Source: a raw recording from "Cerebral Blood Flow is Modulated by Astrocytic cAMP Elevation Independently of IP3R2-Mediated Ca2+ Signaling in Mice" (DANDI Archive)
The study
The authors ask whether raising cAMP in mouse cortical astrocytes changes blood vessel diameter, and whether this needs calcium release through IP3R2. AAV delivers bPAC, a bacterial enzyme that makes cAMP under blue light, to astrocytes. Controls and IP3R2 knockouts serve as comparisons.

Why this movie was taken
It is one of many recordings of astrocyte calcium around a blue-light pulse in bPAC and control mice; it was not chosen for its content and may be uneventful. Male C57BL/6j bPAC mouse, 10 weeks, ketamine-xylazine anaesthesia; somatosensory cortex from above, one-photon macroscope. Left: fluorescence of a red astrocytic calcium indicator (brighter when calcium rises); vessels are dark, single cells unresolved. Right: smoothed brightness change from the first 14 s (mid-grey none, white +20%, black -20%). Blood volume, movement and bleaching also alter brightness; none is corrected. A 25 ms pulse is expected at about 14 s, but is not stored or clearly visible in the file. The clip is an excerpt (raw frames 255-704 of 1600, 5 Hz, three averaged per frame, 0.6 s apart), 0-89.4 s. Scale not recorded; orientation may be altered.

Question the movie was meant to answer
Does fluorescence of the astrocytic calcium indicator change after the blue-light pulse in a bPAC mouse and, if so, when, where and in which direction?

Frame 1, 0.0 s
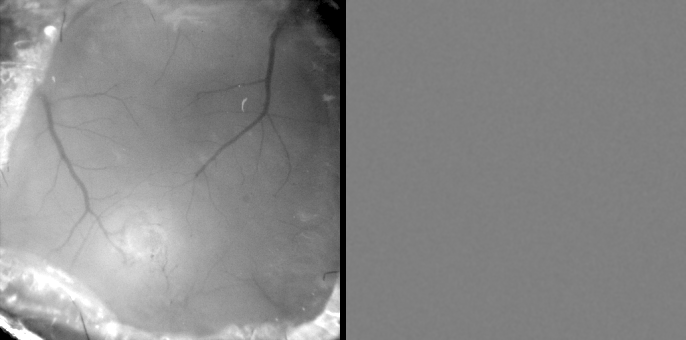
Astrocytes in the somatosensory cortex are at their resting calcium level here, before the light pulse expected at about 14 s. These cells tile the cortex, with fine processes around synapses and endfeet wrapped around vessels, so they can link neural and neuromodulatory signals to blood flow. From other work, much of their large, slow calcium signalling comes from endoplasmic reticulum stores through IP3R2, usually after Gq-coupled receptors make IP3. cAMP is a separate messenger, acting through PKA and Epac. Blue light should switch on bPAC and raise cAMP inside the astrocytes without any receptor being engaged, which tests whether cAMP alone can raise calcium and, in the wider study, change vessel diameter.

Two branching surface vessel trees supply or drain this cortex, dark because blood absorbs light and carries no indicator. The indicator signal is pooled from many cells and is strongest around the end of one tree, probably where virus expression is highest rather than where calcium is highest. The change map is even across the cortex, so no region departs noticeably from its own baseline average. Ketamine-xylazine probably contributes to this quiet, since anaesthesia suppresses spontaneous astrocyte calcium activity in other studies.

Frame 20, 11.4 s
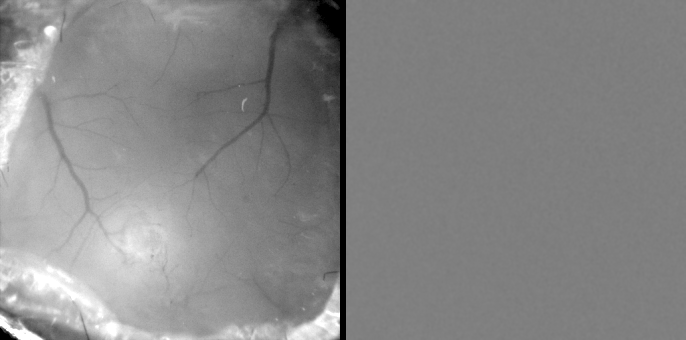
Astrocytes stayed at their resting calcium level for these 11 s: the indicator signal neither rose nor fell beyond frame-to-frame noise anywhere in the cortex, including the strongly expressing patch. No calcium wave or synchronous population event occurred that was large enough to see. Brief events confined to single cells or fine processes could still be happening, because their light is pooled with that of many quiet neighbours.

The surface vessels also kept the same visible course and calibre, and no vessel-shaped pattern appeared in the change map, so blood volume was probably fairly steady too. The map is referenced to this same period, so its average must be near zero, but its evenness from moment to moment shows there was little drift or bleaching. This gives a stable baseline: a sustained change of several percent after the expected pulse would stand out from it.

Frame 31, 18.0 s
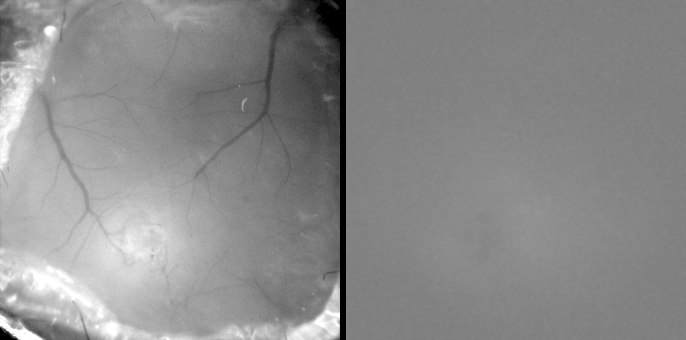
Astrocytes around the strongly expressing patch are beginning a calcium rise. The indicator signal stays at baseline past the expected pulse, first departs from it at 16.8 s (about 0.6%, several times the baseline noise), then reaches roughly 2.7% on the flank facing the other vessel tree by 18.0 s and nearly 2% on the opposite flank. The rise is broad and diffuse. The patch's centre joins in from the start but less strongly, at about 1.4%. That core may be the injection site, where damaged or reactive cells, or a bright unresponsive background, would dilute a fractional change.

A lag of about 3 s fits a multistep route better than a light artefact: bPAC must make cAMP, which must then act on calcium release or entry. In hippocampal neurons, cAMP-gated currents peak about 1.2 s after a 50 ms flash on bPAC [PMC8522238], so much of this lag probably lies downstream of cAMP. Whether this uses IP3R2 stores cannot be told here. Less blood would also brighten the tissue, but the map shows no vessel pattern and visible vessel calibre is unchanged. A spontaneous event remains possible.

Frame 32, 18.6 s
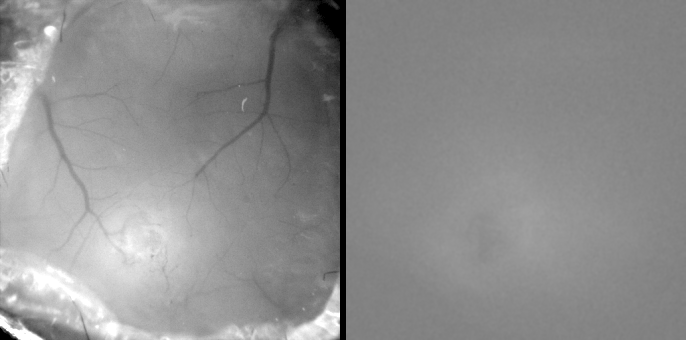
Astrocytes around the strongly expressing patch are still raising their calcium, which supports the earlier reading that a real rise had begun. In 0.6 s the indicator signal on the flank facing the other vessel tree climbs from roughly 2.7% to about 4.5% above baseline, and the brightening now extends around most of the patch and fades into the surrounding cortex. The core rises with its surroundings, but only to about 2.4%, so the response looks like an uneven ring because the core responds less, not because it starts later.

The tissue brightens in place, with no sharp travelling front. This fits many astrocytes responding in parallel, as expected if light raised cAMP in all of them at once, better than a wave passed from cell to cell. The opposite flank trails slightly, at about 3.2%, and scattered light would blur a small front, so a slow spread is not excluded. A gradual climb probably reflects cells joining at slightly different times as well as calcium building within each. The surface vessels show no visible calibre change, and no vessel pattern appears in the map.

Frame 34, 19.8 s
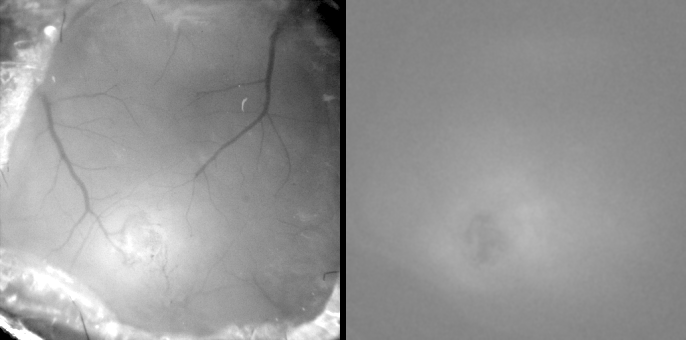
Calcium keeps rising in the astrocytes around the strongly expressing patch, and this is the steepest part of the climb so far. Over 1.2 s the indicator signal on the flank facing the other vessel tree nearly doubles, from about 4.5% to around 8% above baseline, a rate of about 3% per second, and the ring around the core becomes more complete. A climb sustained this long probably means release or entry of calcium still outpaces its removal by pumps. If stores are involved, calcium could be promoting its own release through IP3 receptors. In other cells PKA potentiates release through IP3R1 and IP3R2 [PMC5471599], but the movie cannot test this.

The core has also risen to about 4.6%, so it contains responding cells or receives light scattered from the ring; a diluting, unresponsive background remains plausible. Cortex farther away brightens by 2-3%, through weaker expression or scatter. The surface vessels keep their visible calibre, and the smooth ring does not follow their branches, so blood volume alone is an unlikely explanation.

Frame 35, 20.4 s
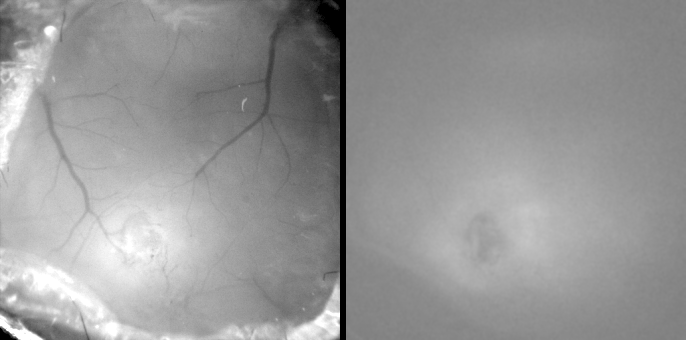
The astrocytes around the strongly expressing patch are still loading with calcium, and the rise has barely begun to ease. In 0.6 s the indicator signal on the flank facing the other vessel tree goes from about 8% to roughly 10% above baseline, while the opposite flank reaches about 8% and the rest of the ring brightens too. The strongest spots stay where they were, so cells seem to be strengthening a response already under way rather than passing it outward. Local differences in light dose, or in bPAC or indicator expression, could set which areas lead.

The core climbs in step but to a lower level, about 6%, and a brighter strip runs through it. Such fine detail suggests superficial structure, perhaps a mix of responsive tissue with damaged tissue or small vessels, rather than one uniformly silent zone. A brief light pulse can outlast itself this way because bPAC stays active for some seconds in the dark and cAMP persists until phosphodiesterases break it down. Surface vessels show no clear calibre change; smaller arterioles are not resolved.

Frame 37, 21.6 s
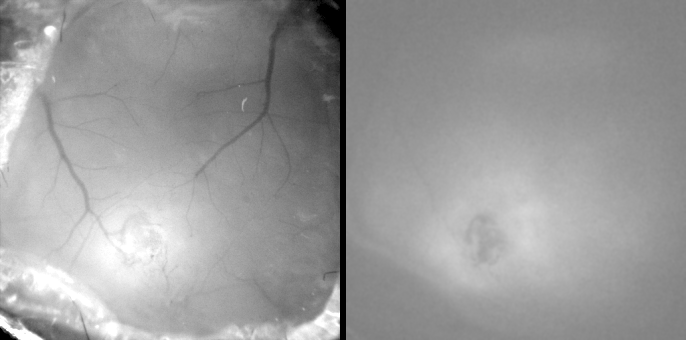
Calcium in the astrocytes around the strongly expressing patch is still climbing, but more slowly, so clearance is beginning to catch up with release or entry. Over 1.2 s the indicator signal on the leading flank goes from about 10% to roughly 12% above baseline, close to 2% per second where it had been about 3%. The opposite flank has reached about 11% and is climbing faster, so later-responding astrocytes are catching up in place. Cortex farther out also brightens more, to 3-5%, through weaker responses or scattered light. The response drops off abruptly at the margin of the exposed cortex, which argues against a general change in illumination.

The core rises too, to about 7.6%, but the gap to the ring widens and its curved dark strands stand out more, as expected if damaged tissue or small vessels lie over responding cells.

A faint dark line now follows part of the nearer vessel tree in the map. It could be indicator-free blood brightening less than its surroundings, slight movement or a small dilation; visible calibre is unchanged, so dilation cannot be claimed.

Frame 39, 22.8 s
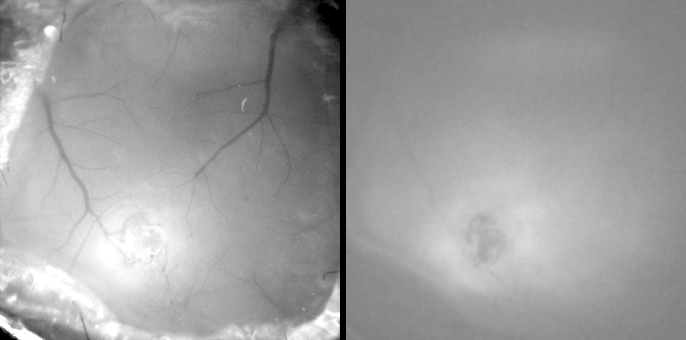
Calcium in the astrocytes on the leading flank of the strongly expressing patch has almost stopped rising, so clearance now nearly balances release or entry there. Over 1.2 s the indicator signal on that flank goes from about 12% to roughly 13% above baseline, less than half the previous step. Pumps returning calcium to stores or out of the cell may be catching up, stores may be partly depleted, or the indicator may be nearing saturation; the movie cannot separate these.

The opposite flank, still rising a little faster, now about matches the leading one, so the ring is evening out in place, still without a sharp travelling front. The core stays well behind, at about 9%, with its dark strands unchanged in shape, which fits fixed tissue structure better than a changing local response.

The dark line along the nearer vessel tree can now be followed farther up the trunk. Non-fluorescent blood against brightening tissue remains the simplest explanation, since visible calibre has not changed.

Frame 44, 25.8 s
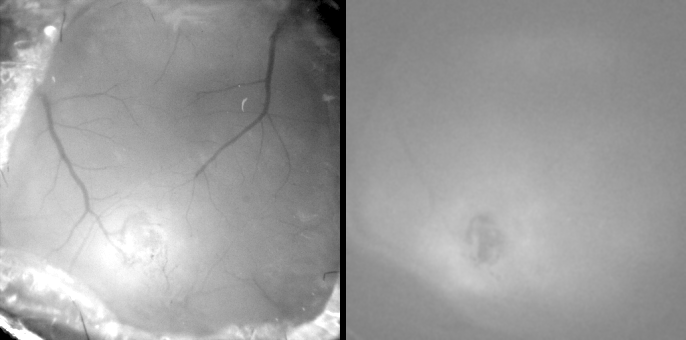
Calcium in the astrocytes around the strongly expressing patch has peaked and begun to fall, so clearance now outpaces release or entry. The indicator signal tops out at about 13% above baseline, at about 23 s on the leading flank and 23.5-24.5 s on the opposite one, roughly 9-10 s after the expected pulse. It then slips to about 10% on the leading flank by 25.8 s. This supports the earlier reading that the climb was slowing. Pumps that return calcium to stores or export it are the probable route, while falling cAMP or desensitised release channels could be weakening the drive; the movie cannot separate these.

The flank that led the rise dims first, leaving the opposite flank the brighter one at nearly 12%. The delay is short, about 0.6 s on the rise. That order suggests each region runs through its own rise and fall with a slightly different delay, although a slow, blurred spread remains possible. Cortex farther out fades too. The core changes less, so it stands out less from the ring.

The dark line along the nearer vessel tree persists faintly, without a visible calibre change.

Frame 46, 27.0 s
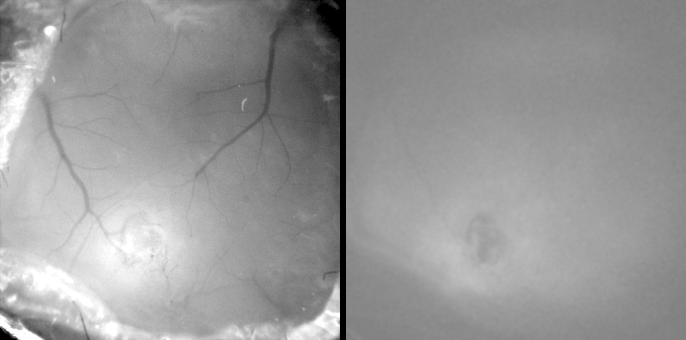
Astrocyte calcium around the strongly expressing patch keeps falling, at about 2% per second against just over 3% per second at the steepest part of the rise, so this is a transient rather than a plateau. Over 1.2 s the indicator signal on the leading flank drops from about 10% to roughly 8% above baseline. The opposite flank also dims but remains brightest, preserving the staggered order, and cortex farther out fades too.

In hippocampal neurons, cAMP-gated currents take about 10 s to fall by half after a 50 ms flash on bPAC [PMC8522238], so cAMP may still be elevated here. If so, calcium is probably limited by its own machinery: depleted stores, channels inhibited by high calcium, and active pumps. Neither cAMP nor stores are measured. Increased blood volume absorbing more light could contribute to the dimming.

The core contrasts less with the ring, mainly because the ring is losing signal. The line along the nearer vessel tree fades as well, in step with the tissue, supporting contrast against brightened tissue, though a small reversing dilation is not excluded.

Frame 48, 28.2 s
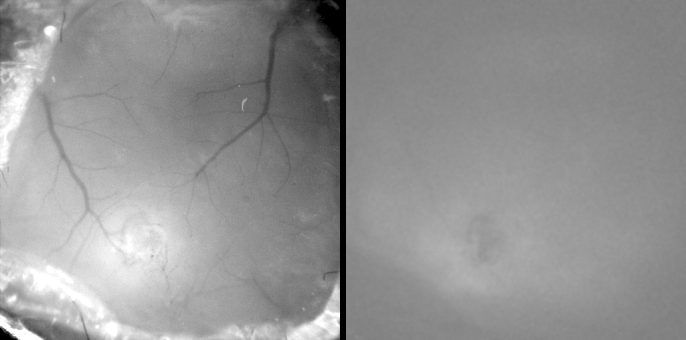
Astrocytes around the strongly expressing patch are still clearing calcium, with no second rise interrupting the fall. Over 1.2 s the indicator signal on the leading flank drops from about 8% to roughly 5-6% above baseline. The opposite flank also dims, to perhaps 7%, and remains the brightest region, so the staggered recovery persists. This step is as large as the last even though much less calcium is left to move. Clearance is therefore not simply slowing in proportion to the load: calcium release or entry may still be winding down, or cells finishing at different times may be straightening the pooled decline.

No part of the exposed cortex has clearly fallen below its baseline, so nothing yet requires increased blood absorption to explain the dimming, although a small contribution could be hidden in it.

The core's dark strands keep their shape but lose contrast as the ring fades, again pointing to fixed, weakly responding tissue. The line along the nearer vessel tree is much fainter, without a visible change in calibre.

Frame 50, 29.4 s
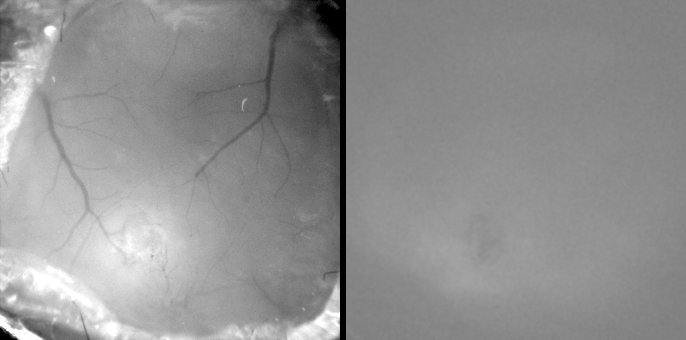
The astrocytes around the strongly expressing patch have cleared most of their calcium load and are nearing rest, and the fall is still almost straight. Over 1.2 s the indicator signal on the leading flank goes from about 5-6% to just under 4% above baseline. The opposite flank dims to about 5% and holds the largest remainder. A pump working on a shrinking load should give clearly shrinking steps, yet the signal keeps losing close to 2% per step. Pooling of staggered cells, or a release or entry that is still switching off, would explain this better than simple pumping alone.

The response fell more slowly than it rose: the leading flank took about 3.5 s from half-height to peak and about 5 s back to half-height. With so many cells pooled, that shape reflects staggered single-cell transients as well as the kinetics within each cell.

The core is now only slightly dimmer than the ring and its strands are barely visible, so it was mainly the response around it that made it stand out. Cortex farther out is still 1-3% above baseline. The line along the nearer vessel tree is barely distinguishable, and visible calibre is unchanged, which favours passive contrast over dilation.

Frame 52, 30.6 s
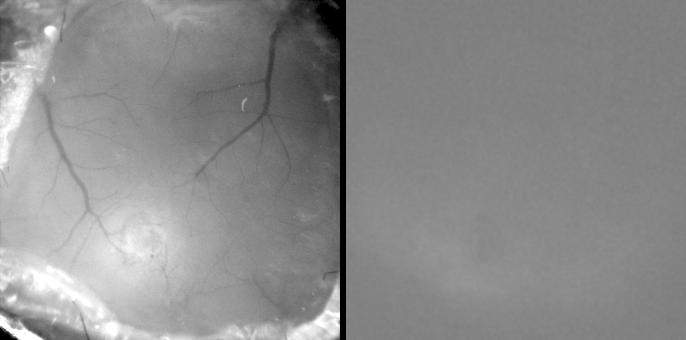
Astrocytes around the strongly expressing patch are now close to resting calcium, so the population response is a single transient lasting roughly 14 s from its first rise. Over 1.2 s the indicator signal on the leading flank falls from just under 4% to roughly 2% above baseline. The opposite flank keeps slightly more, about 3%, so the staggered order holds almost to the end. The signal is still falling at nearly the same speed as before, with no slow tail. The pooled signal therefore shows no sign of a large group of late-recovering cells, though a small one could be hidden.

The near-complete recovery suggests that the cells kept working pumps and were not left overloaded. It does not show that cAMP is back to rest: calcium can recover while cAMP persists.

The core's strands are only just visible, and cortex farther out is near baseline without dropping below it. With visible vessel calibre unchanged, there is still no sign of a blood-volume increase strong enough to darken the tissue.

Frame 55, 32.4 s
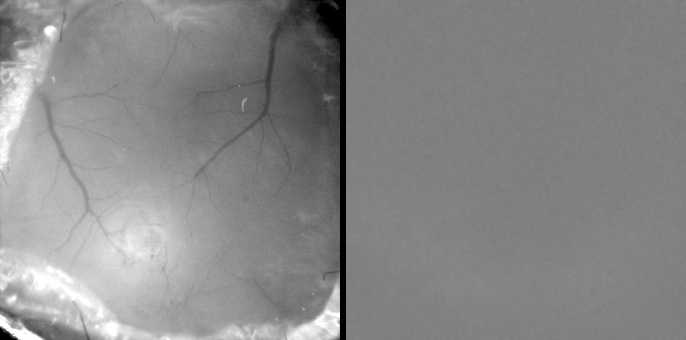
Astrocytes around the strongly expressing patch have returned almost to resting calcium. Over 1.8 s the indicator signal on the leading flank falls from about 2% to within roughly 1% of baseline, and only a trace remains on the opposite flank, so the region that peaked late is also the last to recover. Release or entry has probably dropped back to about its resting rate, letting pumps restore the balance, with no plateau or rebound so far.

The core's strands vanish along with the ring, so the core now matches its surroundings. This supports the view that it was a weak responder rather than a region undergoing a lasting change.

Recovery to baseline also argues against bleaching or tissue damage large enough to leave a clear offset. A small fall caused by extra blood could still cancel a small calcium remainder, but no vessel pattern appears and visible calibre is unchanged. Whether stores have refilled or cAMP has been broken down cannot be seen.

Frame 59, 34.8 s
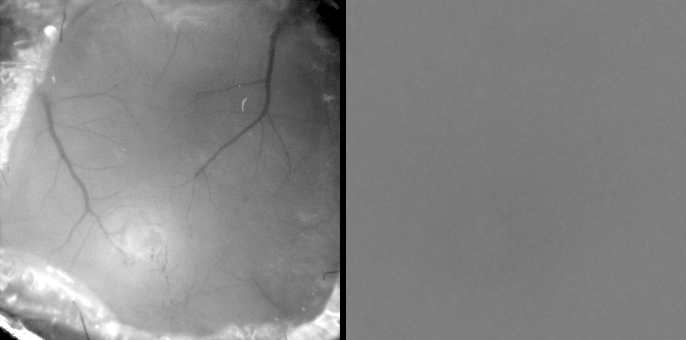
Astrocyte calcium around the strongly expressing patch has completed its return to rest and may now be dipping slightly below it. The last trace on the opposite flank disappears by about 33.6 s, and by 34.8 s the indicator signal on the leading flank lies roughly 1% below baseline. The dip is faint but builds over successive moments, and it is slightly deeper beside the core than within it, like a weak inverse of the earlier ring. The flank that rose and fell first is also the first to go under.

That match suggests an after-effect in the responding cells: pumps still working hard, or partly emptied stores leaking less calcium than usual. Extra blood absorbing light, perhaps from a delayed local dilation of unresolved small vessels, would look much the same, and slight bleaching could add to it. Visible vessel calibre is unchanged and no vessel pattern appears in the map, so the cause is open.

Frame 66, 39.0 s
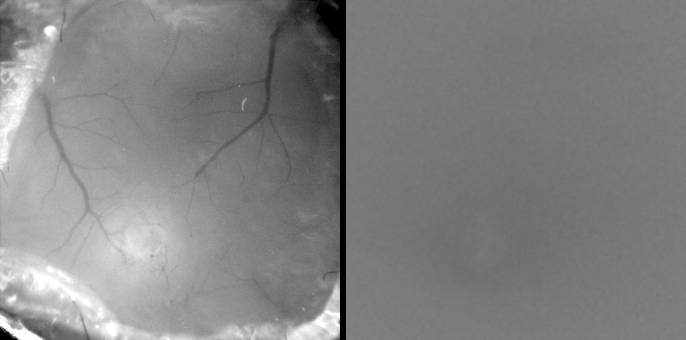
The dip that followed the transient is now clear around the strongly expressing patch, and calcium below its resting level is one possible reason. Over 4.2 s the indicator signal around the core sinks from about 1% to roughly 2.4% below baseline, far more slowly than the transient rose or fell. The dip now surrounds the core on both flanks, while the core stays closer to baseline, so the earlier ring reappears inverted.

That shared geography fits an after-effect in the cells that responded, with pumping or reduced calcium entry holding calcium low while stores refill. Lingering cAMP could also favour removal, but it is not measured. Extra blood in unresolved small vessels remains a strong alternative: superficial fluorescence in the core would be less shadowed by it, giving the same inverted ring. Cortex farther out has dimmed to about 1.3% below baseline. The slow drift of the resting period, about 0.2% per 10 s, would supply only about half of that by now, so bleaching alone does not explain the dip, and a wider blood-volume change or scattered light may contribute. Surface vessels keep their visible calibre.

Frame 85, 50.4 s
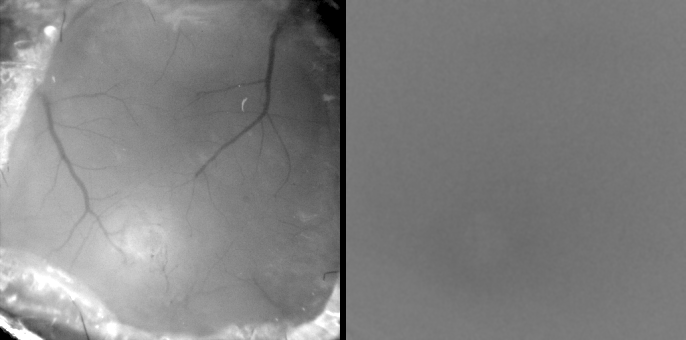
The astrocytes around the strongly expressing patch do not recover from the dip over these 11 s, and no second calcium transient follows. The indicator signal around the core deepens slightly, from about 2.4% to 2.9% below baseline by 45 s, and then holds there. The core stays about 0.6% closer to baseline. The patch lies some 1.2-1.4% below distant cortex, which has itself sunk to about 1.6% below baseline, so nearly half of the dip is local.

A dip this long is harder to explain by a brief pump overshoot alone. Slow refilling of stores, or cAMP effects that outlast the transient, could still hold calcium low. A sustained rise in blood volume in unresolved small vessels would also fit, particularly with the broad, soft margin, but the surface vessels keep their visible calibre and nothing in the map suggests that they have widened. Slow bleaching probably adds to the broad part, since the resting period already showed a drift of about 0.2% per 10 s, though uniform bleaching would not explain the ring.

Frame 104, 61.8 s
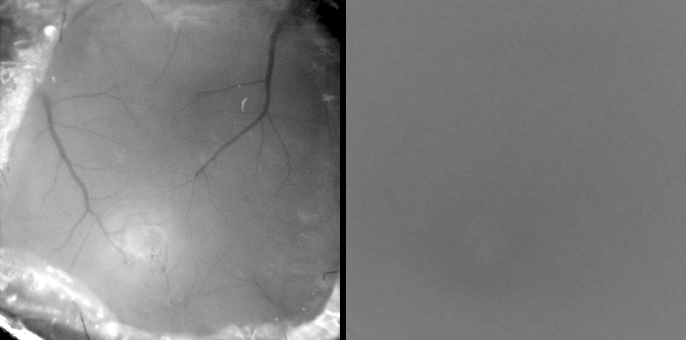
The astrocytes around the strongly expressing patch show no second calcium transient over these 11 s, and the indicator signal around the core stays about 3% below baseline. Distant cortex meanwhile dims a little more, from about 1.6% to 2%, so the part of the dip specific to the patch shrinks from about 1.3% to 1.1%. The core still sits about 0.5% closer to baseline.

By now, almost 50 s after the expected pulse, bPAC has probably returned to its dark state, since cAMP-gated currents driven by it in neurons halve in about 10 s [PMC8522238]. Continued light-driven cAMP production is therefore an unlikely cause of the dip, but slower downstream effects, such as PKA phosphorylation, could persist. Stores still refilling, or extra blood in unresolved small vessels, also remain possible; the surface vessels keep their visible calibre.

The near-constant level around the patch probably hides two opposed trends, a slow bleaching or drift shared by the whole cortex and a slight local recovery. The lack of a repeat fits a single response to one brief pulse, although anaesthesia or incomplete store refilling could also keep the cells quiet.

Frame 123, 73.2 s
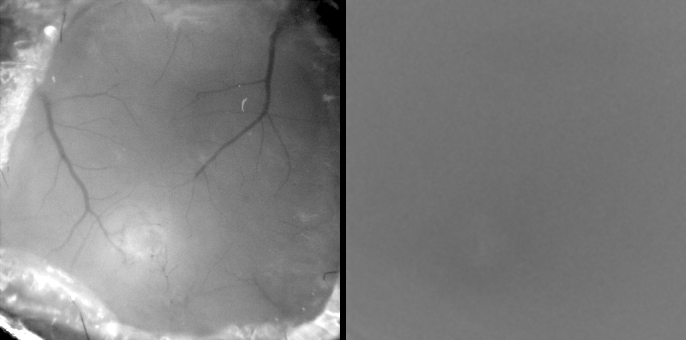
The astrocytes around the strongly expressing patch again stay quiet: no second calcium transient appears, and the indicator signal around the core remains roughly 3% below baseline. The core is still only just distinguishable from the shallow ring around it, about 0.5% closer to baseline.

The dimming is broad. Distant cortex lies about 2% below baseline, and even the margin beyond it about 1%, so only around 1% of the dip is specific to the responding region, and this part has shrunk slightly again. The drift of about 0.2% per 10 s seen in the resting period would by now supply roughly half or more of the distant dimming, so slow bleaching or a drift in illumination probably accounts for much of the shared part.

The remaining local part could still be lowered calcium, or extra blood in unresolved small vessels. It has outlasted the transient by some 40 s, which makes pumps overshooting alone unlikely. The surface vessels keep their visible calibre, so no lasting dilation is evident in them.

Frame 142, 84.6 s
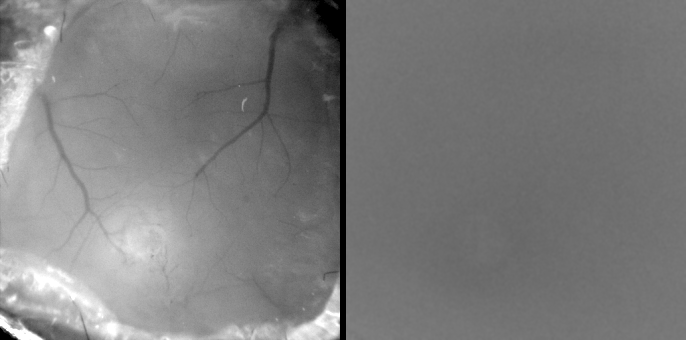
The astrocytes around the strongly expressing patch stay quiet: about 70 s after the expected pulse no second calcium transient has appeared. The indicator signal there drifts to about 3.3% below baseline, but distant cortex drifts further, to about 2.5%, so the local part of the dip is now about 0.9%. It has eased by about a third since its deepest point near 45 s, a slow, partial recovery hidden under the shared dimming. The core's slight offset from the ring has faded only a little.

Seen over the whole clip, these cells gave one rise and fall, followed by a small, slowly easing offset. A response with no repeat suggests that any remaining cAMP signalling is not enough to restart large-scale calcium release, although anaesthesia, partly refilled stores or desensitised release channels could also prevent it. The local part of the offset could still be lowered calcium or extra blood in unresolved small vessels; the surface vessels keep their visible calibre. A single recording without its control cannot prove that bPAC caused the transient.

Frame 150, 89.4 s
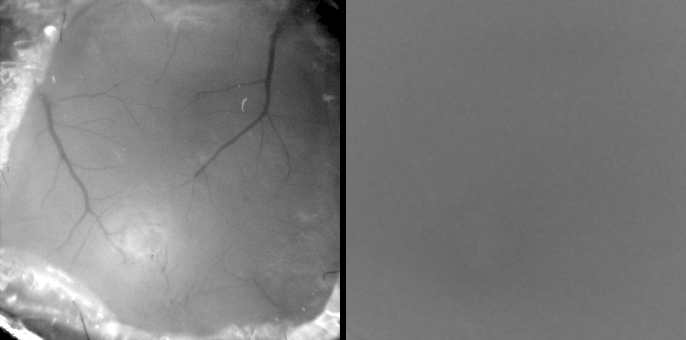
The astrocytes around the strongly expressing patch remain quiet to the end of the clip, about 75 s after the expected pulse. No second calcium transient appears. The indicator signal there ends about 3.4% below baseline, with the core still faintly closer to baseline. Distant cortex has sunk to about 2.5% below baseline, and the surface vessels keep their visible calibre.

Most of the final offset is therefore shared across the cortex and is probably largely bleaching or drift. The remaining local part, about 0.9%, could be blood or calcium.

The movie's answer is one local increase, beginning about 3 s after the expected pulse, peaking about 9-10 s after it and largely over by 18 s. That delay and slow course fit cAMP acting through further steps to raise calcium. Two control recordings from the same study show no such rise at this time, only slow dimming, which supports a role for bPAC; the calcium source can be tested only in the IP3R2 knockouts.

